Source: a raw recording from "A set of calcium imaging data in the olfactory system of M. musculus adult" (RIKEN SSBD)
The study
In vivo two-photon GCaMP imaging at several stages of the adult mouse olfactory system (sensory neuron cell bodies, their axon terminals in glomeruli, mitral/tufted cells), comparing activity during nasal airflow and during odors at several dilutions.

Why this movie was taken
It is one of many odor trials, recorded as a narrow, fast-scanned strip (about 28 Hz) to follow single sniff cycles. The mouse is tracheotomized, with artificial sniffing at one cycle per 0.6 s (inferred). GCaMP3 reports calcium in mitral/tufted cells, inferred to be dendrites in glomeruli. Odor: valeraldehyde 1:100 (inferred from the label), for 12 s; onset is not recorded, inferred at about 55 s. Both panels show the same 437 x 24 µm strip. Top: fluorescence, gray. Bottom: dF/F against the 48-53 s mean; black no change, red to yellow to white increases, blue to cyan decreases. 263 frames, 0.106 s apart, each the mean of 3 scans, covering 48.0-75.8 s of an 81 s recording. The dF/F is blurred (4 µm); motion, bleaching and detector offset are uncorrected.

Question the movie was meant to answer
Does mitral/tufted cell calcium change along the strip around the odor exposure, and if so where, when, in which direction, and with any relation to the sniff cycle?

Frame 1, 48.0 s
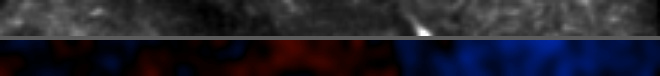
Mitral and tufted cells, the output neurons of the olfactory bulb, fill this strip with GCaMP3-labelled processes, probably dendritic tufts inside neighbouring glomeruli. In the mouse, sensory neurons expressing the same receptor converge on a glomerulus and release glutamate onto these tufts, while periglomerular and short-axon cells shape the drive through inhibition. Other work shows that airflow alone can excite some sensory neurons, partly mechanically, so mitral/tufted calcium can rise and fall with each sniff before any odor arrives. Here artificial sniffing fixes that rhythm at about 0.6 s, and valeraldehyde will test which territories it excites, suppresses or shifts in timing.

The bulb is now in its pre-odor state, driven only by airflow, yet calcium is not uniform. The finely textured neuropil on one side of the single brightest process, perhaps a dendrite or a cell edge, sits modestly below its own baseline mean, whereas the dimmer neuropil across from it sits slightly above. The change of sign near that process suggests separate glomerular territories, possibly at different sniff phases. One frame cannot distinguish this from slow spontaneous drift or slight tissue motion; a below-mean value may simply be the trough of a cycle rather than inhibition.

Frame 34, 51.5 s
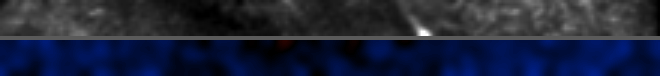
Mitral and tufted cells already follow a steady rhythm before any odor. Calcium in the textured neuropil beyond the bright process rises and falls about 8% either side of its mean, with peaks near 48.2, 48.8, 49.5, 50.0, 50.6 and 51.2 s, and the far end does the same at about half that size. The 0.6 s period matches the artificial sniff, so each airflow cycle probably drives a small synchronous input. In other work, sniff-patterned or continuous airflow excited sensory axons in about half of all glomeruli, and airflow-responsive mitral cells reached some 80% (PMC13116878).

The territories are not in step. The far end peaks about 0.08 s before the textured territory, which is why neighbouring regions can show opposite signs in one frame. Receptors with different airflow sensitivity, or different local inhibition, could set such a lag. The dim middle changes by only about 1%. At 51.5 s nearly the whole strip is low because both territories are close to their troughs. The calcium below the mean is therefore a sniff phase, and not inhibition.

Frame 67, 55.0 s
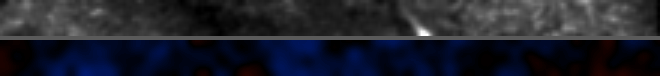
Mitral and tufted cells keep the same airflow-paced rhythm, with no sustained response yet. The textured territory peaks near 51.8, 52.5, 53.0, 53.6, 54.3 and 54.8 s, at 3-9% above its mean, and falls about 8-11% below it between peaks. The far end cycles with it at smaller amplitude and a slight lead. The differences from cycle to cycle are small, so the drive is regular and probably comes from airflow; spontaneous bursts would be less even.

The dim middle shows only a weak rise at 52.7 s, close to its noise. Calcium in these territories therefore has room to move both ways when odor comes: volleys can grow, or the rhythm and the activity beneath it can be silenced. The bright process dips near 53.3-54.0 s and recovers, a change confined to its outline that could equally be slight tissue motion.

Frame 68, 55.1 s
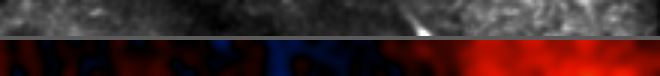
Mitral and tufted processes in the textured neuropil beyond the bright process take up calcium together. Within about 0.1 s, this territory goes from near its mean to about 21% above it, roughly twice the height of any pre-odor peak. Its fine texture brightens in place, which argues against tissue motion. The rise falls off fairly sharply toward the bright process. The dim middle stays slightly below its mean, and the far end rises only weakly.

So steep and shared a rise suggests a synchronous volley of sensory glutamate onto tufts of one glomerulus or a few with similar drive, opening NMDA receptors and voltage-gated calcium channels. In other work, gap junctions and glutamate spillover help tufts of one glomerulus fire together.

The rhythm of the preceding seconds predicts a trough here at about 55.15 s. A rise of this size at that moment is unlikely to be another airflow peak. It fits the first valeraldehyde reaching the epithelium, and three repeat trials show the same step at 54.9-55.1 s.

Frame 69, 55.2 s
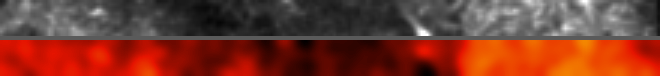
Mitral and tufted processes at the far end of the strip now join the response. Their calcium was close to its mean at 55.1 s and about 0.1 s later is about 25% above it, as the same dim patches of neuropil brighten in place. The textured territory beyond the bright process, already active, climbs to about 45% and remains the strongest. The dim middle rises only slightly, perhaps from sparse dendrites or out-of-focus light.

The rise therefore involves at least two territories separated by a weakly responding gap. The far end probably belongs to other glomeruli whose sensory input arrives later, or whose tufts are held back briefly by periglomerular inhibition. Under airflow alone the far end led by about 0.08 s; here it follows. Three repeat trials show the same order, with a lag of about 0.08 s in each when both are timed at half their rise, so unequal amplitude is a less likely explanation.

Such uneven recruitment argues against a uniform brightness shift from tissue motion, although the adjacent high and low spots at the bright process may reflect slight displacement. Both territories now exceed any earlier airflow peak, so this is probably the first valeraldehyde drive.

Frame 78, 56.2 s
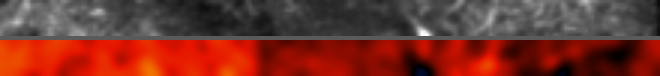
Mitral and tufted processes in the two active territories now part ways. The far end peaks near 55.3-55.4 s, sinks by 55.6 s, peaks again near 55.9 s and is still clearly raised at 56.2 s. These peaks, about one artificial sniff apart, continue the pre-odor rhythm at roughly three times its size, so each airflow cycle probably now delivers a stronger volley of sensory glutamate.

The textured territory instead holds a plateau of about 50% from 55.3 to 55.7 s, without a comparable dip, then drops from 46% at 55.8 s to 13% at 56.2 s. So fast a fall suggests that drive stopped abruptly, perhaps through periglomerular inhibition or a pause in sensory input, with GCaMP3 decay limiting how quickly it shows. One oblique process there, probably a dendrite, brightens most at 55.6-55.9 s and lags the surrounding fall.

The weakly raised middle now meets the far end at a sharp edge, possibly a glomerular border. Opposite changes in the two territories argue against uniform tissue motion. The textured response is not yet a sustained valeraldehyde response.

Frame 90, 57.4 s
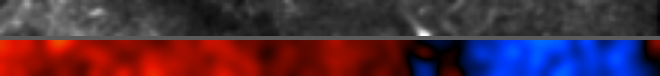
Mitral and tufted processes in the textured territory go from excitation into suppression, while the far end stays active. Calcium in the textured neuropil crosses its pre-odor mean near 56.4-56.5 s and reaches about 26% below it by 57.4 s, with barely a pause for the sniff near 57.0 s. The drop starts in a block about 90 µm wide, roughly one glomerulus, then spreads to the oblique process, which had lagged. The neuropil just beyond the block stays slightly raised and the texture holds its place, so tissue motion is unlikely.

This is far below the pre-odor troughs, at about 10%, so more than the airflow pulses has been lost: steady firing beneath them must have fallen too. Valeraldehyde has probably recruited periglomerular and short-axon inhibition; lost sensory input could look the same. In other mice, mitral/tufted suppression survived block of GABA-B presynaptic inhibition and disappeared when glutamate receptors were blocked, which favours feedforward inhibition (PMC8578712).

The far end peaks near 56.5 s, dips at 56.9 s, peaks again near 57.1 s and sinks by 57.4 s, in keeping with 0.6 s sniff-paced excitation. The textured territory's opening rise now looks like a transient before suppression.

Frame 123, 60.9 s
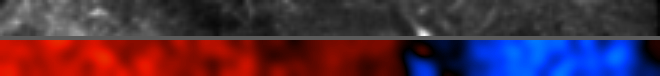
Mitral and tufted cells settle into a sustained, two-signed state: sniff-paced excitation at the far end and steady suppression in the textured territory. Suppression deepens slightly to nearly 30% below the mean by about 58.6 s, then holds through 60.9 s. The textured rhythm shrinks to about 1%, roughly an eighth of its pre-odor size. Such a floor would fit output dendrites whose airflow-driven and spontaneous firing has largely stopped, leaving resting calcium, probably under continuing periglomerular and short-axon inhibition. Sustained loss of sensory input could produce the same plateau.

The far end swings between about 17-20% and 44-46% above its mean, with peaks near 57.8, 58.3, 58.9, 59.5, 60.1 and 60.7 s. Each airflow cycle therefore probably brings one volley of nearly constant strength, about three times the pre-odor one. At the peaks, this excitation stops abruptly at the weakly raised middle, supporting a glomerular border there.

Persistence over several seconds favours a valeraldehyde response over an ordinary airflow fluctuation, and opposite stable signs argue against uniform bleaching.

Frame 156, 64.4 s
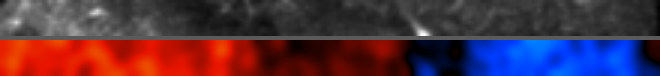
Mitral and tufted cells hold the two-signed state for another 3.5 s. Far-end calcium keeps its sniff rhythm, peaking every 0.6 s or so and never falling to its pre-odor mean, but the response has begun to adapt. Peaks ease from about 44% near 61.9-62.5 s to 39% near 64.3 s, and the cycle average is now about 28%, against about 37% in the first seconds of odor. Three repeat trials decline in the same way. Sensory neurons may be adapting, or bulb inhibition may be growing; bleaching could add a little.

Suppression in the textured territory barely changes, even in its fine spatial pattern, as the far end cycles. That supports a calcium floor with little residual sniff-driven activity, though not whether inhibition or lost input maintains it.

The middle also declines, from about 13% to 10% above its mean, and the part nearest the far end slips to near its mean by 63.9-64.4 s. Its signal may be partly its own, from sparse local dendrites, and adapting too.

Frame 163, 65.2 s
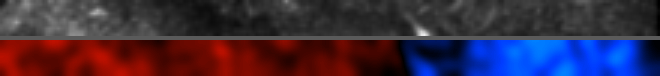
Mitral and tufted cells at the far end go through a full calcium cycle within one sniff-length interval. Their neuropil is strongly raised at 64.4 s, falls to a trough near 64.6 s, peaks again by about 64.9 s and is low again at 65.2 s. The spacing of about 0.6 s matches artificial sniffing, so each airflow cycle probably delivers a new pulse of valeraldehyde-driven sensory glutamate. Airflow itself is not shown, so its phase remains unknown. Even at the troughs calcium stays about 15% above the pre-odor mean, perhaps through continuing drive or because GCaMP3 does not fully decay between volleys.

The suppressed textured territory moves by only about 1% through the same cycle. Averaged over many cycles, this trace of rhythm peaks with the far end and lacks the 0.08 s lag the territory had before odor. Part of it could therefore be scattered or out-of-focus light, leaving little sniff-driven input of its own. The middle rises weakly near 64.8 s, before the far-end peak. Across the odor period it leads by about 0.09 s, so this territory probably has its own, earlier sniff phase.

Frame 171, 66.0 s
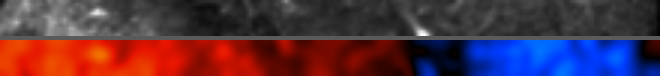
Mitral and tufted cells at the far end keep following the sniff rhythm, and the shape of each cycle is now clear. Their calcium sits at a trough at 65.3 s, jumps across the whole territory by 65.5 s, declines more gradually to a low near 65.8-65.9 s, then jumps again by 66.0 s. With the peak near 64.9 s, this gives three peaks about 0.5-0.6 s apart. So abrupt and shared a rise suggests a synchronous sensory glutamate volley; the slower fall probably combines fading input, calcium clearance and GCaMP3 decay.

The weakly raised middle is visible at 65.3 s, before the far-end jump, fades beside the border by 65.7 s and partly recovers at 65.9 s while the far end is low. This repeated lead weakens noise or out-of-focus light as explanations and favours a separate, earlier sniff phase, though the swing is small.

The textured territory stays suppressed, varying by only about 1%, so these volleys evoke little visible calcium there.

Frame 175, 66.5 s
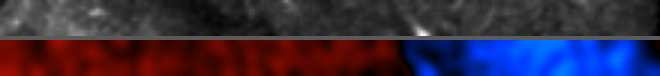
Mitral and tufted cells at the far end complete another decay after the volley at 66.0 s. Their calcium holds through 66.1 s, starts to fall by 66.3 s and drops most between 66.3 and 66.5 s, until the territory is only weakly above its pre-odor mean. The same tufts dim in place, so this is loss of calcium signal, probably from sensory glutamate stopping between airflow pulses, with clearance and perhaps feedback inhibition setting the pace. Earlier peaks predict another rise near 66.6 s; without it, this fall could mark the end of valeraldehyde drive, inferred at about 67 s.

At this low, the far end matches the middle and their border vanishes, so it separates response strengths rather than being visible at every phase. The middle dips beside the border near 66.3 s and recovers slightly by 66.5 s, again consistent with an earlier phase, but barely above noise.

The textured territory stays suppressed with at most a trace of the cycle, as expected if its tufts remain largely cut off from these volleys.

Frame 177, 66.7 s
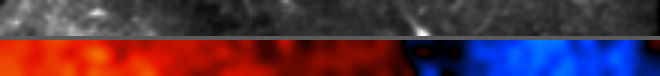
Mitral and tufted cells at the far end receive another excitatory volley, so the fall at 66.5 s was a sniff-cycle trough and not the end of valeraldehyde drive. Their calcium climbs from only weakly above its pre-odor mean at 66.5 s to clearly raised at 66.6 s and strongly raised at 66.7 s, as the same patches of neuropil brighten in place. The timing, roughly 0.6 s after the rise at 66.0 s, meets the prediction and supports sensory glutamate arriving once per airflow cycle. This rise takes at least two averaged frames, so recruitment is not always the single-frame jump seen earlier, though where the frames fall within the cycle could explain that.

The middle strengthens in patches at 66.6 s, then mostly levels off or eases while the far end keeps climbing, again consistent with weaker, earlier-peaking input.

The textured territory stays suppressed through this volley too, so its tufts still show no matching excitation.

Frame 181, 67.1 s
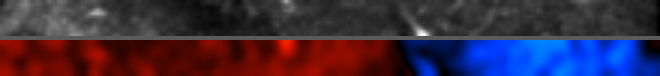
Mitral and tufted cells at the far end complete another sniff cycle. Their calcium holds near its peak through 66.8 s, begins to fall at 66.9 s, drops most by 67.0 s and is only weakly above the pre-odor mean at 67.1 s. This trough comes about 0.6 s after the last, so the sensory glutamate pulse has probably ended for this cycle while clearance and GCaMP3 decay shape the fall.

The middle reaches its low near 66.9-67.0 s and is already recovering at 67.1 s, most clearly at one small bright structure, while the far end is still low. It now equals or exceeds the far end, which spilled out-of-focus light from there could not explain, and its lead is clearer than before. Its tufts probably receive input earlier in the airflow cycle.

The textured territory stays suppressed. Valeraldehyde offset is inferred at about now, but this trough alone cannot show it; the next far-end volley, expected near 67.2 s, is a better test, although airflow alone could also evoke a rise.

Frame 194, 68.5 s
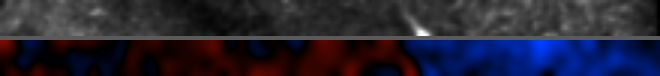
Mitral and tufted cells now leave the two-signed odor state, and excitation ends before suppression does. The expected far-end volley arrives by 67.3 s but reaches only 16%, less than half the one at 66.7 s. Calcium then falls through 67.5 s to near its pre-odor mean by 67.7 s, rises only weakly at 67.8-68.0 s and is patchily below the mean at 68.3 s. Valeraldehyde drive has therefore probably ended, leaving at most small airflow-driven cycles. The middle fades more slowly, reaching near its mean after about 68.1 s.

As excitation fades, suppression briefly deepens: the textured territory sinks from about 30% to 33% below its mean, and the neuropil between it and the bright process goes from 6% to about 12% below. Inhibition may be outlasting a small odor-driven excitation that had offset it, although less scattered light would look similar.

By 68.5 s much of that suppression has lifted, from 32% below the mean to 13% in about 0.2 s, as the fine texture brightens in place. So abrupt and shared a recovery suggests synchronous sensory input reaching tufts again, perhaps an airflow volley no longer blocked by fading periglomerular inhibition. Return of previously lost input, or rebound firing, would also fit. Calcium is still below its mean, so recovery is incomplete.

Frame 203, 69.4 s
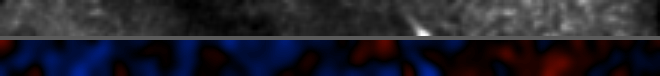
Mitral and tufted cells in the textured territory leave suppression in pulses. The partial recovery at 68.5 s continues to 68.6 s, then reverses as calcium sinks again by 68.8-68.9 s. A second rise begins at 69.0 s, jumps across the territory to clearly above the pre-odor mean at 69.1 s, peaks at 69.2 s and falls back near that mean by 69.4 s. The fine texture brightens and dims in place, so tissue motion is unlikely.

Two peaks about 0.6 s apart, the second much larger, suggest that each airflow cycle again delivers sensory glutamate as odor-evoked inhibition wanes; recovering sensory input could look the same. This restores the rhythm the territory showed before odor and lost during it. The second peak, about 16% above the mean, is already somewhat higher than the largest pre-odor airflow peaks, near 11%, so excitability or drive may be starting to exceed its earlier level.

The far end stays near its mean, dipping slightly at 68.8 and 69.4 s, consistent with at most weak airflow-driven cycles.

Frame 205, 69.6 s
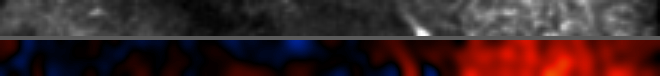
Mitral and tufted cells in the textured territory receive a third post-odor volley, now well above the pre-odor mean. Their calcium stays near that mean through 69.5 s, then jumps across the territory within one averaged frame, about 0.1 s, as the fine texture brightens in place. Rises near 68.5, 69.1 and 69.6 s are spaced by about one artificial sniff, strengthening the case that airflow again delivers synchronous sensory glutamate to these tufts. Periglomerular inhibition has probably waned enough to let it through, although restored sensory input or rebound excitability could also contribute.

The rise is strongest in a block roughly 90 µm wide. It weakens sharply before the bright process and more gradually on the other side. This block largely overlaps the one suppressed first but lies about 20 µm closer to the bright process, so one glomerulus may dominate both responses without their margins being identical.

The far end and middle show only small, mixed changes near their means, so no comparable volley reaches them and uniform tissue motion is unlikely.

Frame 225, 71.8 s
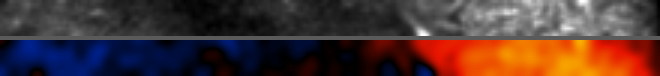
Mitral and tufted cells in the textured territory now overshoot their pre-odor state, reversing the odor-period suppression in sniff-paced steps. Calcium peaks near 69.7, 70.4, 71.0 and 71.5 s, climbing from about 40% to 63% above the pre-odor mean, and the troughs between rise from 12% to about 34%. The spacing is one artificial sniff, and the swing of about 30% is nearly twice its pre-odor size, so airflow-driven volleys have returned larger and on a rising floor. Simple restoration of the old rhythm is not enough. Rebound excitability, inhibition falling below its usual level or an odor-off sensory response could each amplify the volleys; incomplete decay between them may add. In other mice, mitral cells occasionally gave off-responses to odor (PMC4219419).

The dimmer fine processes toward the bright process join and follow the same swing, probably as neighbouring dendrites sharing the input.

The far end, once excited, drifts about 5% below its mean, and its airflow rhythm is weaker than before odor. The middle stays at its mean, so general bleaching is a poor explanation. Sensory adaptation or lingering inhibition fits better.

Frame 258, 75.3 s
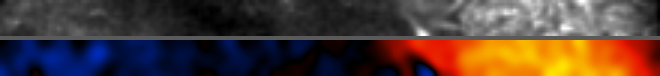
Mitral and tufted cells in the textured territory hold their post-odor overshoot for another 3.5 s, about 8 s past the inferred valeraldehyde offset. Airflow volleys ride on it: calcium peaks near 72.2, 72.8, 73.4, 74.0, 74.6 and 75.1 s, between 61% and 72% above the pre-odor mean, and falls only to 28-44% between peaks. The largest peak is at 73.4 s, and the last cycles are slightly lower, so the state has stopped growing but has not settled. The same fine processes brighten and dim in place.

Persistence this long makes a brief rebound less likely as the sole cause. Reduced periglomerular inhibition, continuing sensory input or a slow excitability shift fits better. Three repeat trials show the same overshoot at the same time after quiet baselines, so a chance spontaneous high state is unlikely.

The far end stays about 7-8% below its mean, with small sniff cycles at about half their pre-odor size. Its resting brightness recovers between trials, and the middle does not fall with it. Lingering inhibition or adapted input therefore fits better than bleaching.

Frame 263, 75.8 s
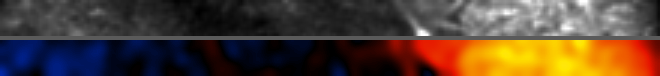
Mitral and tufted cells in the textured territory go through one sniff-length calcium cycle on top of their overshoot. Calcium falls from a high near 75.1-75.2 s to a trough near 75.5 s, about 34% above the pre-odor mean, then climbs through 75.7 s to about 63% at 75.8 s, where the movie ends, as the same fine processes dim and brighten in place. The roughly 0.6 s from one high to the next fits airflow delivering sensory glutamate each cycle.

Most of the territory stays clearly above its pre-odor mean even at the trough. A raised floor carrying larger pulses fits reduced periglomerular inhibition or higher excitability, although incomplete GCaMP3 decay could contribute.

The far end stays modestly below its mean with a faint cycle of about 4% from trough to peak, rising by 75.7 s, slightly before the textured territory. Airflow still reaches it but drives it less than before odor. The middle rises faintly at 75.5-75.7 s, perhaps again reflecting an earlier phase, but barely above noise in a single cycle.

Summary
Mitral and tufted cells integrate glomerular glutamate from sensory neurons with local inhibition, and here neighbouring territories give opposite responses to probably the same valeraldehyde pulse. Before odor, both main territories already cycle every 0.6 s, the textured territory by about 8% either side of its mean and the far end by about 4%, probably driven by airflow. At 55.1 s the textured territory jumps first and the far end follows about 0.08 s later. The textured territory holds a plateau to about 55.7 s, falls below its mean by 56.5 s, and stays nearly 30% below it until 68.3 s with its rhythm almost erased. The far end is excited in one pulse per sniff, about three times its airflow size, and declines by roughly a third before ending near 67.7 s.

The textured territory partly recovers at 68.5 s, pulses above its mean from 69.1 s and overshoots from 69.7 s to the movie's end, with sniff pulses about twice their pre-odor size. Periglomerular and short-axon inhibition probably made the suppression and its waning the recovery, but neither inhibition nor sensory input was measured.

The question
Largely answered. Calcium clearly changes, and direction depends on place: the far end is excited (about 55.2-67.5 s), then sits up to 8% below its mean; the textured territory rises briefly, is suppressed (56.5 to about 69 s), then overshoots; the middle rises weakly, by 10-20%. Frames at 66.0 and 75.8 s show the two opposite patterns. The sniff relation is strong: a 0.6 s cycle explains about 90% of the fast variation in the far end throughout, and in the textured territory before and after odor. The far end leads the textured territory by about 0.08 s under airflow. Airflow is not recorded, so the phase within the sniff is unknown. Three repeat trials give the same sequence at nearly the same times, so a chance event is unlikely. Odor timing and identity remain inferred, and no blank trial was available. Opposite signs, in-place changes and recovery between trials argue against motion or bleaching as the main cause.

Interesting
1. The textured territory overshoots for at least 6 s after suppression lifts, with a raised floor and larger airflow pulses. It recurs in every trial examined, so the link to this stimulus sequence is fairly sure. The cause is not: rebound excitability, reduced inhibition and an odor-off sensory response all fit. Blank trials, longer recording and sensory-terminal imaging would test it.

2. Suppression falls well below the pre-odor airflow troughs, nearly erases the rhythm, and outlasts far-end excitation by about a second, deepening slightly as that excitation ends. Inhibition may silence both airflow-driven and steady firing. I am sure of the sequence, unsure of the cause, although in other mice such suppression survived presynaptic GABA-B block and needed glutamate receptors, which favours feedforward inhibition (PMC8578712). Imaging sensory terminals and periglomerular cells together, or locally blocking GABA-A receptors, would separate inhibition from lost input.

3. Territories keep different sniff phases. The middle leads the far end by about 0.1 s and the far end leads the textured territory by about 0.08 s under airflow, yet at odor onset the textured territory comes first. These orders recur across four trials, so confidence is good for the far and textured territories and moderate for the middle, whose swing is only 1-2%. Full-rate traces aligned to recorded airflow, at several sniff rates, would test it.

